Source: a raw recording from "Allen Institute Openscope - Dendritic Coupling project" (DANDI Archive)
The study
Awake head-fixed mice, free to run on a wheel, watched Gabor-patch sequences and natural movies. They were habituated to these patterns, which were violated in later sessions. Two depths of a visual cortical area were imaged together to ask whether coupling between apical dendrites and cell bodies depends on how well visual input matches predictions.

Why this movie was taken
It is one recording of many, an excerpt not chosen for what it shows. Male mouse 644972 (Rbp4-Cre;Camk2a-tTA;Ai93, 160 days old), lateromedial visual area. Layer 5 pyramidal neurons express GCaMP6f (brighter when calcium rises with activity). Left: nominal depth 26 µm, aimed at apical dendrites. Right: 317 µm, aimed at cell bodies. Bright cells can ghost at the same spot in the other panel. Gabor sequences run throughout (four 0.3 s images, 0.3 s blank, every 1.5 s); violating sequences at 7.9-10.6, 27.4-30.1 and 43.9-49.6 s. Recorded running speed is 0 cm/s throughout. 160 frames, 0 to 50.11 s, about 0.32 s apart, each averaging 3 raw frames (9.5 Hz), which blurs responses to single images. Motion-corrected and denoised by the authors; contrast fixed over time but set separately per panel. Scale not recorded; picture may be rotated or mirrored.

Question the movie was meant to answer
How does activity in each plane behave over time, and does it differ between regular and violating sequences?

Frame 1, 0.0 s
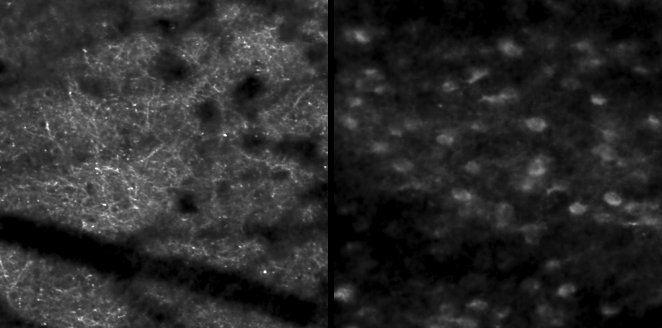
Layer 5 pyramidal neurons are being sampled at two points along their length. In the superficial plane their apical tufts branch into a dense mesh of thin processes and bright puncta. A blood vessel crosses this mesh as a broad unlabelled band, and smaller dark gaps are probably vessels or unlabelled cells. In the deep plane, scattered rounded cell bodies appear, some with a dimmer centre as expected if GCaMP6f stays out of the nucleus, along with short streaks that are probably dendrites cut obliquely.

From other work, the cell body integrates largely feedforward and local input near the base, while the tuft receives much of the feedback from higher areas. Somatic spikes can travel back into the tuft, and dendritic calcium spikes can drive bursts. The experiment asks whether coupling between these compartments changes when a learned Gabor sequence is violated.

The mouse is stationary, and regular sequences are running. Several cell bodies glow moderately and others are barely visible, with none standing out as intensely active. One frame cannot separate resting calcium and indicator level from firing, so this is a reference. Nor does it show which tuft branches belong to which cell bodies, so comparisons between planes are at population level.

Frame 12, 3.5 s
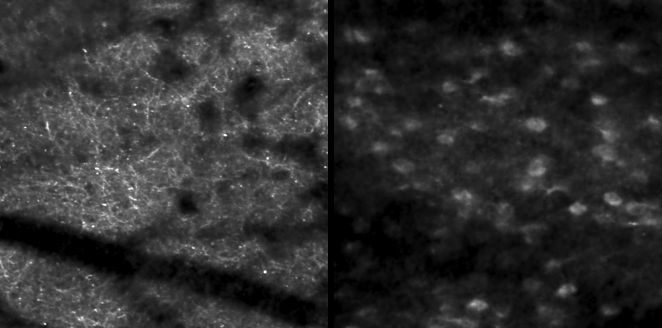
A few layer 5 cell bodies fire briefly, while the population as a whole stays near its starting level. The soma at the edge of the deep plane was bright at 0 s and nearly gone by 0.6 s, so it was probably caught just after a short burst. That fall fits calcium being cleared and GCaMP6f releasing it within a few hundred milliseconds.

Other somata follow. A corner soma rises modestly around 1.9 s, then two well-separated somata, one on the opposite side of the field and one low in it, brighten together at 2.2 s and fade by 2.8 s. Another low soma is brighter at 3.5 s. Most of this timing is scattered, which suggests sparse firing driven by image preference or by spontaneous activity; the paired rise could be brief shared drive or chance. About two regular sequences cannot separate these.

The tuft mesh shows no clear matching change. Small or single-branch signals could be lost among the many overlapping processes, so this does not show that tufts and somata are uncoupled.

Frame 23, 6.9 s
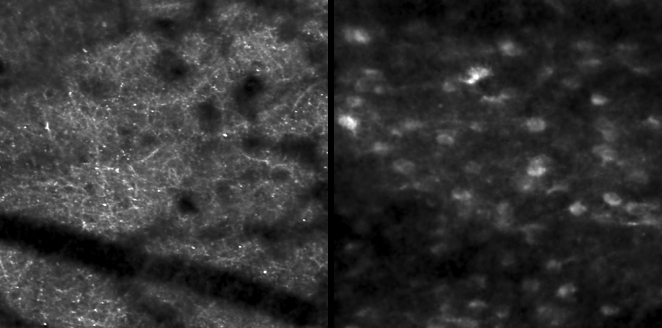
At least two well-separated layer 5 neurons fire strongly at about the same time, after some 2 s of near-quiet. Their somata sit near starting level at 6.3 s and are the brightest in the deep plane by 6.9 s, while a corner cell and a central soma rise less. So steep a rise probably reflects a burst of spikes or shared drive. The violating sequence begins only at 7.9 s, so this is not a response to it. The preceding regular sequence drew no comparable response, so these cells do not fire strongly to every sequence.

The low soma that was bright at 3.5 s peaks at 3.8 s and fades by 4.1 s, again a brief event. In the tuft plane, a few short, scattered segments brighten at 3.8 s with that peak, and one short process at the edge brightens at 6.3 s and settles by 6.9 s. The first could be the low neuron's branches or a coincidence, since it is seen once; the second precedes the strong somatic firing, so nothing links it to these somata.

One streak I called a dendrite now lights up as a lumpy body, so it is probably at least partly soma.

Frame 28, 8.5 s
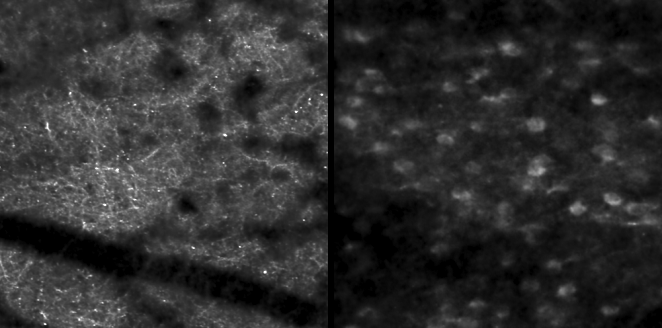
A second group of layer 5 neurons fires as the first falls silent, so activity passes between different cells rather than the whole population staying active. The lumpy neuron is already dimming at 7.2 s, whereas the edge soma stays bright until then and drops by 7.6 s, probably because it kept spiking slightly longer. By 7.6 s several somata on the opposite side have brightened. One of them peaks at 7.9 s and fades over the next two frames, and two somata low in the field also rise briefly.

At 1.5 s spacing, the first group fired early in the regular sequence and the second near its end. Different image preferences could explain this, but so could spontaneous firing.

The second group began rising before the violating sequence started at 7.9 s. Over that sequence's first 0.6 s no new soma fires strongly, although the unexpected image may not have appeared yet. One short tuft branch across the vessel does brighten, from 7.9 s to a peak at 8.2 s, without a clear somatic partner. The wider mesh does not change, so there is no population-level violation response so far.

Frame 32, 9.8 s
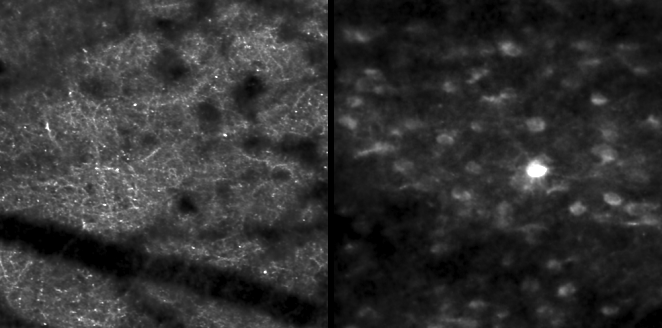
One central layer 5 neuron fires what is probably a strong burst while nearly all its neighbours hold steady. It is dim through 9.1 s, brightens on one side of its soma at 9.5 s and saturates the display by 9.8 s. Calcium therefore builds over two successive frames, more gradually than the single-frame jumps at 6.9 s, as a sustained run of spikes would produce. Thin processes radiating from the soma also light up. They are probably its proximal dendrites, loaded with calcium as spikes spread back into them. The dimmer glow just beside it may be scattered light rather than a second active cell.

An elongated structure on the opposite side of the field rises at 9.8 s, more weakly.

At 1.5 s spacing, a second violating sequence should begin near 9.4 s, just as the burst starts. The first, from 7.9 to about 9.1 s, evoked nothing like it. A response to violation, image preference and spontaneous bursting all remain possible for a single event. The tuft mesh shows no comparable surge, but this neuron's branches cannot be identified there.

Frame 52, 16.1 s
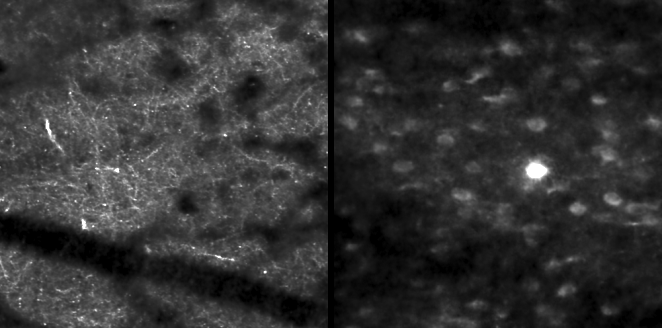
The central layer 5 neuron keeps re-firing, and a few tuft branches now rise and fall with it. After dimming to 10.7 s, its soma bursts three times, saturating at 11.3 to 11.7 s, 12.9 s and 16.1 s, with partial clearance at 12.3 s and a low at 15.1 to 15.4 s. Repeated bursts fit this better than one long event. Other cells take brief turns: an edge soma saturates at 12.0 s and a side soma flares at 14.2 s, and unrelated tuft branches flash at 11.0, 13.2 and 14.2 s.

Several tuft segments, including one beside the vessel and one at the far side, brighten in all three bursts and are back in the mesh at 12.3 and 15.1 s. They do not overlie the soma, so ghosting does not explain the match; only a faint patch directly over the soma is probably ghost. They may be this neuron's own apical branches, or other neurons' branches sharing its drive. The same segments barely changed at 9.8 s, although the soma saturated then too. In V1, about 40% of somatic transients fade before reaching the tuft, probably when spikes come at low frequency (PMC6974354), so a similar failure is possible here.

All three bursts follow the violating sequences, so violation is not required.

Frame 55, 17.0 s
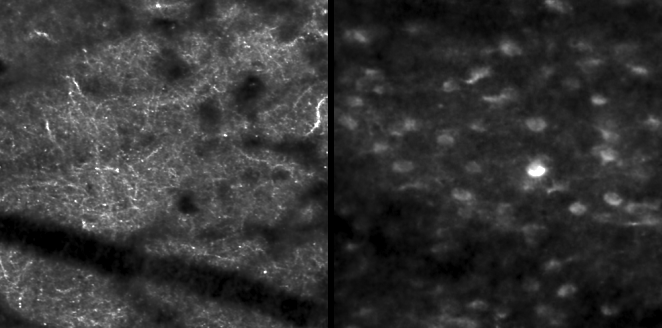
The central layer 5 neuron is clearing calcium after its burst while a different set of tuft branches switches on. Its soma dims steadily from 16.1 s, and by 16.7 s only a crescent still saturates. The crescent is probably thicker cytoplasm beside a nucleus that largely excludes GCaMP6f. The tuft segments that peaked with it fade sooner, most of the way by 16.4 s, including the one beside the vessel. This keeps up their association without proving ownership, and suggests faster clearance in thin processes.

A branch at the opposite edge of the tuft plane, which also brightened at 6.3 and 11.0 s, begins to rise at 16.7 s and is intense by 17.0 s, when several shorter, scattered segments also light up. Because they rise as the central soma falls, they probably belong to one or more other neurons. In the deep plane, the lumpy neuron that fired at 6.9 s and two or three profiles near the field edge brighten modestly at 17.0 s. Shared drive or spikes spreading into the tuft could explain this, but a source soma outside the field is equally possible. Only regular sequences are running, so violation is not needed for tuft activation.

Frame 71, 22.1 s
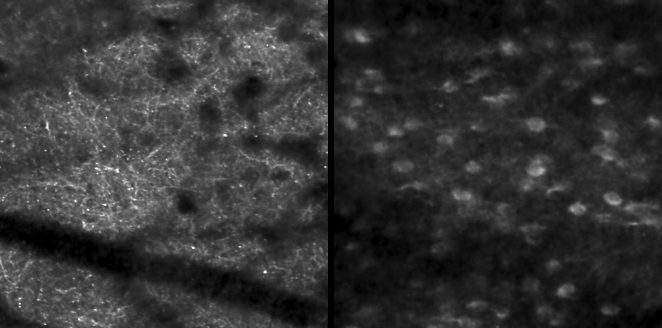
The central layer 5 neuron winds down over several seconds, while other neurons and tuft branches fire in turn. At 17.3 s the lumpy neuron and a soma cut off by the field edge fire strongly, and several of the short tuft segments lit at 17.0 s reach their peak, as the intense edge branch is already falling. Either soma could own those segments, but the lumpy neuron's burst at 6.9 s lit none of them. All are back in the mesh by 18.0 s. Thin processes clear calcium quickly because they have much membrane for little volume, so these were probably brief events.

The central soma falls fast until about 18.6 s, then more slowly, with a small new rise at 20.2 to 20.5 s, so the tail probably mixes clearance of a large calcium load with a few fresh spikes.

The corner soma brightens at 19.5 s, drops by 20.5 s, nearly saturates at 21.1 s and fades by 22.1 s. At 1.5 s spacing, both peaks fall near the end of a regular sequence, yet it is dim at the same phase at 18.0 s, so any such response is unreliable. Tuft branches across the vessel flash at 19.5 to 19.9 s but stay dark at its larger peak, so they are probably not its own.

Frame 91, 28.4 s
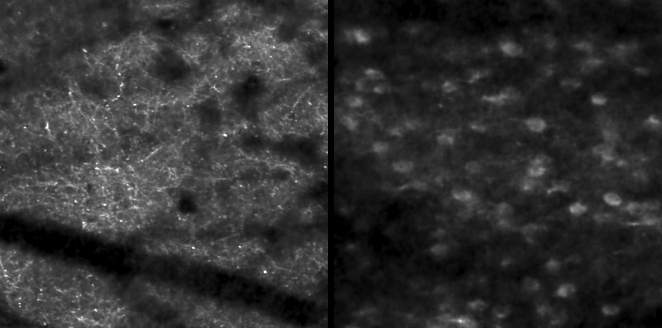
The layer 5 population stays mostly quiet through the regular sequences, broken by a few brief events, until a tuft branch and a different soma become active during the second violating period. A soma near the side of the deep plane is strongly bright at 23.0 s and nearly back to its starting level by 24.3 s, as a short burst would produce, and a low soma rises weakly at 23.6 s. At 24.6 to 24.9 s several scattered tuft segments light up together for about 0.6 s while no sampled soma rises with them, so they probably belong to a neuron whose soma lies outside the deep plane. The central neuron keeps dimming until about 26.2 s, then holds low with a darker centre, so its long tail is probably mostly calcium clearance.

From 28.0 s, a beaded tuft process brightens along its length, and a soma at the far edge of the deep plane rises to a peak at 28.4 s. Neither stood out at 27.4 s, when the violating sequence began. In a related V1 study the unexpected image came fourth (PMC10860604); if so here, this rise 0.6 s into the sequence would precede it. Similar isolated events occurred during regular sequences, and one coincidence cannot show that the two belong to one neuron.

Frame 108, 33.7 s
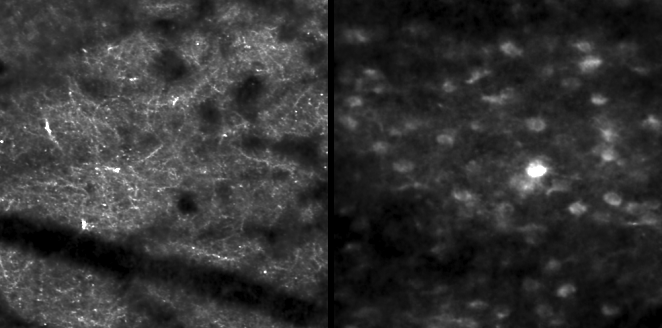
The central layer 5 neuron restarts in steps, and tuft segments join only its second full burst. Its soma rises slightly at 29.6 s, during the second violating sequence, bursts to saturation at 32.5 s, clears to a low level by 33.1 s and bursts again at 33.7 s. Several tuft segments, including those beside the vessel and at the far side, stay flat at 32.5 s but stand out at 33.7 s. As at 9.8 s, a strong somatic event can leave these branches silent. Spike frequency, dendritic inhibition or the presence of feedback input could decide which bursts reach the tuft.

The beaded process and far-edge soma fade by 29.3 s while violating sequences continue. The corner soma peaks briefly at 28.7 s, near the end of the first violating sequence, and the recurring edge tuft branch flickers at 29.0 s; neither is sustained. After regular sequences resume, different cells fire in quick succession: an edge soma at 31.2 to 31.5 s, a low soma with the edge tuft branch at 31.8 s, another soma very strongly at 32.1 s, an edge soma at 32.8 s and others by 33.7 s. Here the sampled activity is stronger after the violation than during it, though one such period cannot establish a difference.

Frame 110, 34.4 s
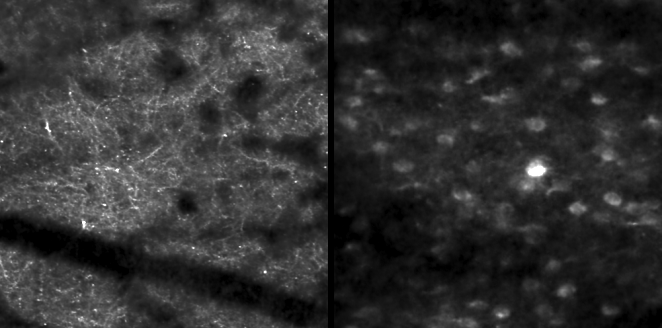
The central layer 5 neuron stops adding calcium and begins to clear it, while the tuft segments that joined its burst switch off at different speeds. Its soma stays saturated through 34.0 s, then the saturated part shrinks by 34.4 s. Several short tuft segments have largely faded by 34.0 s, whereas the branch beside the vessel and another at the tuft's far side are still bright then and only weaken by 34.4 s. The slower pair follows this soma better. The faster segments may be thinner branches of the same neuron or belong to other cells.

The glow next to the soma falls by 34.0 s although the soma does not, so it is probably a separate active cell or dendrites rather than only scattered light, as I suggested at 9.8 s. Two neighbours toward the field edge also dim gradually, and a soma low in the field brightens modestly at 34.4 s. All this occurs during regular sequences.

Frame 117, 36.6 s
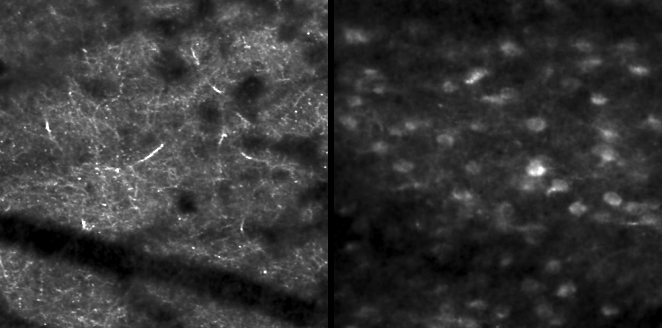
Several layer 5 neurons become active together at 36.6 s, and many tuft branches switch on in the same frame after about 2 s of declining activity. The central soma clears calcium until 36.2 s, then rises modestly, probably from a few new spikes. The tuft segments beside the vessel and at the far side fade and recover with it, which strengthens their association.

A longer mid-field process and several short segments brighten more sharply. None of these joined the central neuron's earlier bursts, so they probably belong to another neuron. Three deep structures rise with them: the lumpy neuron, an edge soma, and the hooked profile beside the central neuron, now looking like a soma with an emerging dendrite. The lumpy neuron fired at 6.9 and 17.3 s without lighting these branches, so it is a poor candidate. Shared drive or a soma outside the deep plane could explain the match.

Separately, a low soma fires from 35.0 s, peaks at 35.3 s and fades by 35.9 s, with no clear tuft partner. At 1.5 s spacing, both events fall early in regular sequences, but many sequences evoke neither.

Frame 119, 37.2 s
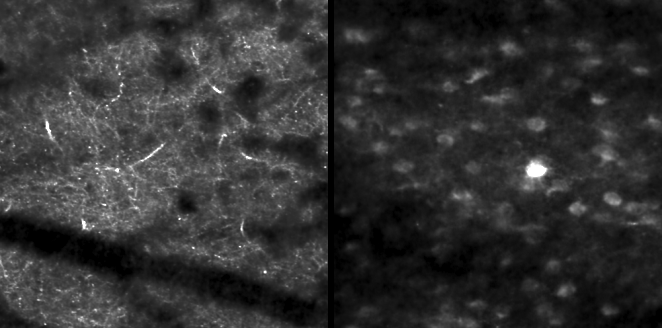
The central layer 5 neuron builds into a full burst as tuft activity reaches its widest extent so far, probably from more than one neuron. Its soma saturates by 36.9 s and stays so at 37.2 s, with proximal dendrites lit around it. The tuft segments beside the vessel and at the far side peak at 36.9 s, as they did in several earlier bursts. The modest rise in my last note was therefore probably this burst's onset rather than a few isolated spikes.

The mid-field process and at least six shorter pieces peak in the same frame, but they were silent in all earlier central bursts, so they are unlikely to be this neuron's branches. The hooked neuron has already dimmed by 36.9 s. The lumpy neuron and the edge soma stay bright until then and fade by 37.2 s, but the lumpy neuron's earlier bursts lit none of these pieces. An unsampled neuron firing at the same moment fits best, and shared drive could have recruited both cells.

By 37.2 s most of these branches are weakening while the soma is still saturated, as expected if thin processes clear calcium faster, although saturation hides part of the soma's decline. This strong tuft–soma coactivity again occurs during regular sequences.

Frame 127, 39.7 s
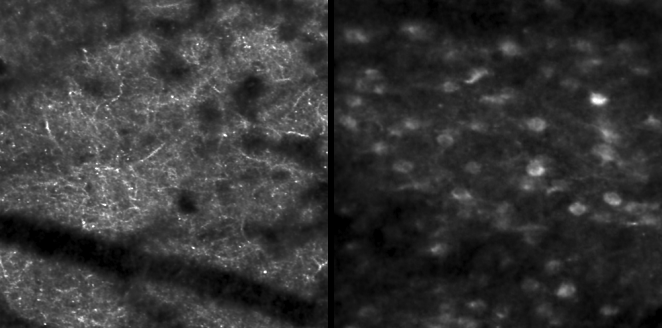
The central layer 5 neuron clears calcium after its burst as activity passes to other cells and branches. Its soma's saturated part shrinks by 37.5 s, and by 39.7 s a dim centre with a brighter crescent is visible again. The tuft branches that joined the burst fade sooner: most are close to the mesh by 38.1 s, though a few stay faintly raised. This supports faster clearance in thin processes, with no sign of renewed spiking to reload them.

The recurring edge tuft branch is bright from 37.8 to 38.4 s and gone by 38.8 s. It also lit at 6.3, 11.0, 17.0, 29.0 and 31.8 s, each time within about 0.3 s of the end of one sequence and the start of the next. Such timing could mean a response to the blank, to the first image, or to its expected arrival. A soma cut off by the field edge rises weakly at 37.8 to 38.1 s but did not at 11.0 or 31.8 s. In V1, tuft events without a somatic event were rare, about 1.4% (PMC6974354), so a soma outside the field is more likely than a local dendritic spike.

At 39.7 s a soma near the side of the deep plane brightens sharply, the lumpy neuron and several others rise modestly, and a different edge branch and one across the vessel light up.

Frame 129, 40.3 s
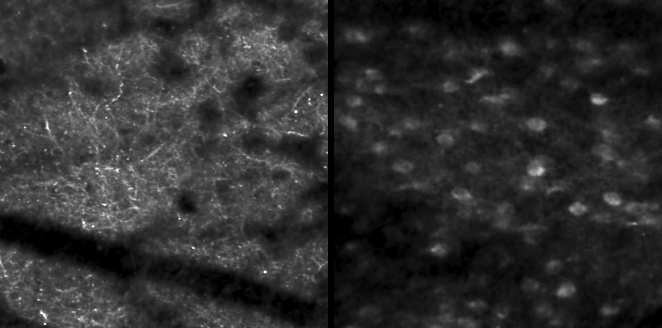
The burst of activity in layer 5 breaks up within about 0.6 s, as individual neurons and tuft branches peak in turn and start clearing calcium. The side soma is already dimming at 40.0 s and is lower again by 40.3 s. A different soma, low in the deep plane, is just rising at 39.7 s, flares at 40.0 s and falls by more than half by 40.3 s, which suggests a very short burst of spikes.

In the tuft, the edge branch seen at 39.7 s keeps brightening to 40.0 s, then falls. It is therefore out of step with the side soma. The lumpy neuron, which climbs to 40.0 s and drops by 40.3 s, matches it in time, but its stronger bursts at 6.9 and 17.3 s did not light this branch, so shared drive or an unsampled soma is more likely. The branch across the vessel near the field edge is bright at 39.7 and 40.0 s and nearly gone by 40.3 s, close to the low soma's timing. Another short branch across the vessel lights up at 40.0 s and stays bright after the low soma fades.

The central neuron continues its slow decline. This staggered activity falls within a regular sequence, so it needs no violation.

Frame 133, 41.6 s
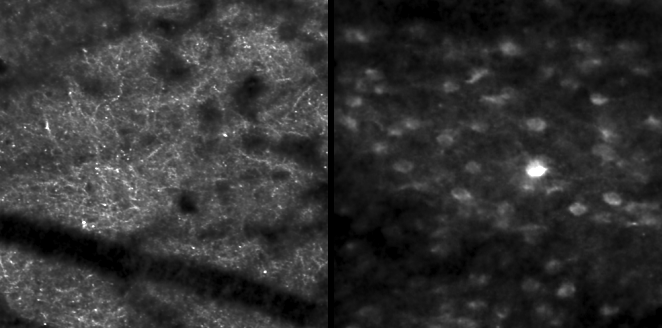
The central layer 5 neuron launches another strong burst soon after its previous calcium load has nearly cleared. Its soma dims slightly until 41.0 s, its crescent brightens sharply by 41.3 s, and most of the soma saturates at 41.6 s with short proximal dendrites glowing around it. Renewed spiking therefore refills the soma within about 0.6 s.

The tuft branches from the earlier activity fade by 41.0 s, including the edge branch and those across the vessel. The segment beside the vessel brightens only weakly with this soma, and the far-side segment hardly changes. Tuft involvement is therefore much smaller than at 36.9 s, again showing that a somatic burst need not load the tuft. A small profile near the side soma flares at 41.3 s and weakens by 41.6 s.

At 1.5 s spacing, this burst starts about 0.4 s after a regular sequence onset near 40.9 s. All the earlier large bursts, at 9.8, 11.7, 12.9, 16.1, 32.5, 34.0 and 36.9 s, also peaked 0.4 to 0.8 s after an onset. This is unlikely to be chance and suggests that the first images drive this neuron. Many sequences evoke no burst, so image content, such as orientation, or internal state must also matter.

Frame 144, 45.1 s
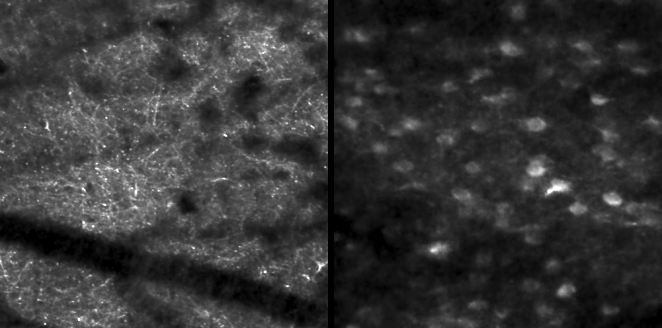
The central layer 5 neuron bursts again, then clears calcium as other neurons take their turns and violating sequences begin. Its soma dims by 42.2 s, saturates again at 42.9 to 43.2 s and declines steadily through 45.1 s. The burst again comes in the first half of a regular sequence, but this time the segments beside the vessel and at the far side stay flat, as at 9.8 and 32.5 s. No burst appears in the violating sequence from 43.9 s, but it skipped many regular sequences too.

A side soma flares at 42.5 to 42.9 s and a low soma at 43.5 to 43.8 s, both fading quickly. Both fired before the violation, so neither is responding to it.

By 45.1 s, around the end of the violating sequence's fourth image, the hooked neuron and another low soma light up, and many tuft pieces brighten, including the branch across the vessel and mid-field processes. A violation response is possible. However, the same low soma and the same branch across the vessel also rose together at 40.0 s, in a regular sequence; this repeat supports a common neuron or shared drive. The mid-field pieces are not those seen with the hooked neuron at 36.6 s, so they give no such support.

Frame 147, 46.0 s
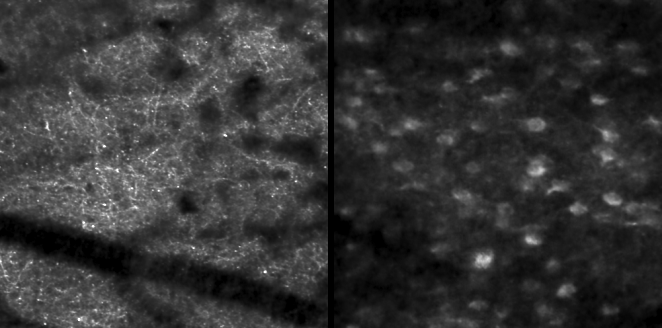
Activity in layer 5 passes to a new pair of neurons as the previous group clears its calcium. The hooked neuron and the low soma that fired with it dim from 45.4 s. Two other low somata begin to brighten at 45.7 s and are clearly active by 46.0 s, while profiles near the field edge rise more modestly.

The tuft branch across the vessel is nearly back in the mesh by 45.4 s, before those earlier somata have cleared, as fast clearance in thin processes would allow. An upper mid-field process peaks at 45.4 s, when the hooked neuron is already falling, so it is less likely to belong to that cell. The new somata have no obvious tuft partner.

At 1.5 s spacing, a second violating sequence starts near 45.4 s, so the new pair rises during its early images. This could be a response to those images, a delayed effect of the previous violation, or chance. The central neuron changes little and shows no new burst.

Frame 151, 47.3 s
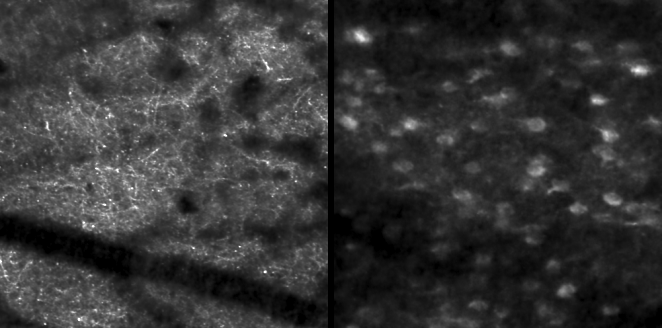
Layer 5 activity passes rapidly through several more neurons, with different cells firing in the second violating sequence and early in the third. The two low somata lose most of their calcium signal by 46.6 s, so their activity was brief. An edge soma is already rising at 46.3 s, saturates at 46.6 s and fades through 47.3 s, while an upper soma flares only around 46.6 s. A corner soma and another at the opposite edge then start rising at 47.0 s and are bright by 47.3 s.

In the tuft, an edge branch across the vessel is brightest around 46.6 to 47.0 s, roughly with the edge soma. Short upper branches stand out at 47.3 s, with the newest pair. Shared drive or spikes invading the tuft could explain both matches, but branch ownership is unseen.

At 1.5 s spacing, these groups straddle the third violating onset near 46.9 s. Such turnover gives little sign of one synchronized violation response, though cell-specific responses remain possible. The central neuron shows no new burst.

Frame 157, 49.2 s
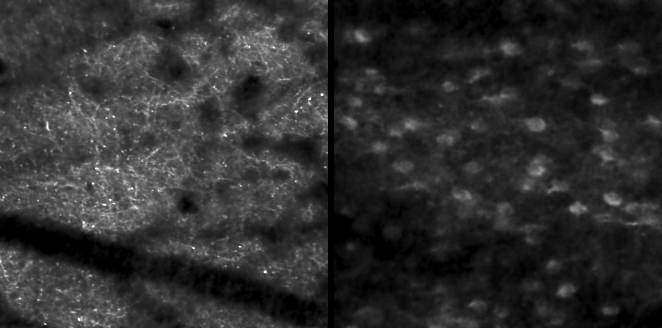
The corner layer 5 neuron fires again before it has cleared its calcium, while the opposite edge neuron that lit up with it goes quiet. The corner soma loses about two thirds of its rise by 47.6 s, climbs to saturation by 48.2 s and then fades, so these are two separate bursts within a second. The edge soma falls steadily and is near its starting level by 48.2 s. The short upper tuft branches are already much weaker at 47.6 s and do not return at the corner soma's peak, so they match the edge neuron better.

At 1.5 s spacing, the second peak comes near the end of the third violating sequence, the same phase at which the corner soma peaked at 19.5, 21.1 and 28.7 s. Its burst at 47.3 s and a weaker rise at 6.9 s came early in a sequence, however, so late-image tuning is at best partial. Two of its late peaks fell in regular and two in violating sequences, so neither tuning, violation nor chance can be excluded.

A soma beside another labelled cell brightens at 48.5 to 48.8 s, around the fourth violating onset, and fades by 49.2 s. A few tuft puncta near the field edge brighten at 48.8 s and stay bright after it fades, so this cell is not their obvious source. The central neuron stays without a burst.

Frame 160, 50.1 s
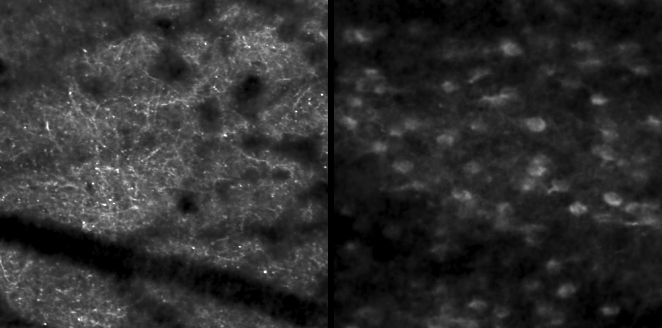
Several tuft branches switch on together for a fraction of a second while the sampled layer 5 somata stay steady or keep clearing calcium. At 49.5 s, a short upper process, a mid-field process and a pair of edge processes brighten together. They weaken by 49.8 s and are nearly back in the mesh by 50.1 s. The edge puncta from my last note also fade. No sampled soma rises with these branches: the corner soma and a low soma only dim, and the hooked and central neurons show no new burst. Shared feedback driving local dendritic spikes could explain this, but so could a spiking neuron whose soma lies outside the deep plane.

At 1.5 s spacing, the tuft event falls near the fourth image of the last violating sequence. A violation response is possible, but similar tuft events without a soma match occurred during regular sequences. Across this excerpt, activity is sparse and passes between cells, with several tuft–soma coincidences but no consistent population difference between regular and violating sequences; three short violating periods could miss a modest effect.

